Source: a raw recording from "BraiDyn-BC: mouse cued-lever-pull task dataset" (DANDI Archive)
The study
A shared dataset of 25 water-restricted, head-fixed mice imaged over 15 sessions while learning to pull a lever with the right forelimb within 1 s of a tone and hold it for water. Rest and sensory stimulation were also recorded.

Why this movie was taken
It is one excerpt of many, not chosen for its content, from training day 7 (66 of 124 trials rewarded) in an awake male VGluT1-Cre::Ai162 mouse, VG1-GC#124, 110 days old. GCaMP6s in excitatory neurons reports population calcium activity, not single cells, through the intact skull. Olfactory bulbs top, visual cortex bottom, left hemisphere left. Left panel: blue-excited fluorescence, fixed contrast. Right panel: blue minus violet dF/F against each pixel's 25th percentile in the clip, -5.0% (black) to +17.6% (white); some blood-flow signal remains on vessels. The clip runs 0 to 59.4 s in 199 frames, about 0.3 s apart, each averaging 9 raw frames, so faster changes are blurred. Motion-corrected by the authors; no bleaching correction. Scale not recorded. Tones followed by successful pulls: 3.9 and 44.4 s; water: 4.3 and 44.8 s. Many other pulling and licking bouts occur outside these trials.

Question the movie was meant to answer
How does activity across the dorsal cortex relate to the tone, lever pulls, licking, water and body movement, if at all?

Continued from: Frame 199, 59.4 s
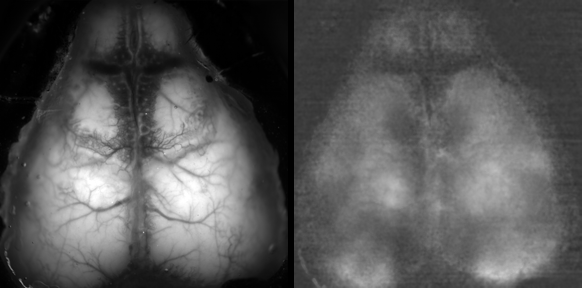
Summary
The dorsal cortex cycles through broad activations in which large populations of excitatory neurons fire together on both sides, as callosal and shared subcortical inputs would allow. Frontal-motor cortex rises by 4 to 7% within a second of each of the 15 lick bouts that begin after the clip opens, most of them combined with lever pulling (4.2, 12.0, 19.2, 32.4, 37.5, 40.5, 44.7, 54.0 s). Frontal cortex then fades while limb somatosensory cortex persists for up to about two seconds (36.3, 39.0, 55.8 s), often while a lever bout continues, probably from limb or trunk feedback. Visual cortex can start weakly before a bout (21.6 s), surge just after one (22.8, 26.1, 41.4 s) or remain active almost alone in a still animal (42.9 s), so it has partly independent drive. Paired posterolateral patches, probably whisker cortex, appear in quieter intervals (3.9, 18.6, 44.1, 58.2 s); a pair at 31.5 s lies farther back, probably in lateral visual cortex. The olfactory bulbs tend to peak about a second after motor cortex, but also collapse by themselves. Midline vessel glow marks most lick onsets; its vessel-shaped pattern suggests blood or out-of-plane movement, which probably inflates some diffuse rises, and deep dips may include uncorrected blood absorption.

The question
The movie answers partly. Licking, pulling and body movement are the main correlates: limb somatosensory activity follows the body-movement record (r about 0.84 in two-second averages; frontal-motor 0.70), and the same broad activation occurs with unrewarded bouts (12.0, 19.2, 32.7, 37.8, 54.6, 58.8 s) as with the two rewarded pulls. Frontal-motor cortex follows licking better than pulling in this clip, but the two overlap, another session of this mouse did not show the same split, and the pull at 27.0 s activates it without a lick. This fits other mouse tasks in which widespread bilateral activity appears with movement and is absent when the animal does not respond [PMC8324299], and is largely explained by movement [PMC8285666]. Tone, pull, licking and water fall within about 0.4 s in only two trials, and no missed tone is listed here, so their shares cannot be separated within this clip. In a later session of the same mouse, one tone missed without any pull or lick evoked no broad activation, which argues against a large tone response but is a single trial. Activation at 4.2 s begins before water. The left hemisphere shows no consistent advantage for the right-forelimb pull; at 48.6 s right forelimb cortex is far stronger. Visual activity at 42.9 s accompanies no recorded event, while the 22.8 s surge follows a pull and lick.

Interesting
1. Visual cortex activates while sensorimotor cortex falls (23.7, 42.9 s), with a strong midline frontal-retrosplenial strip only the first time. Visual peaks often come about a second after a bout, so eye movement, visual input or a change of internal state as movement ends are candidates. The dissociation is fairly certain, its cause is not. Pupil and eye tracking, then recording in darkness, would test it.

2. Paired patches at the whisker-cortex position precede broad activation four times, twice without a rewarded tone, and the body is mostly still. Whisking before movement is plausible, with moderate confidence in the barrel label; most bouts start without them. Whisker video, stimulation mapping and trimming would test it; counting patches with no following activation would show whether they predict movement.

3. The bulbs collapse within about 0.6 s (23.7, 31.8, 42.3 s). Mitral and tufted cell activity changes with sniffing [PMC6306510], but the drop seems fast for GCaMP6s. The blue-excited signal falls almost as much before correction, so the violet subtraction did not create it, though blood or motion may still contribute. Confidence is low to moderate. Nasal airflow recording with bulb electrophysiology would distinguish these.

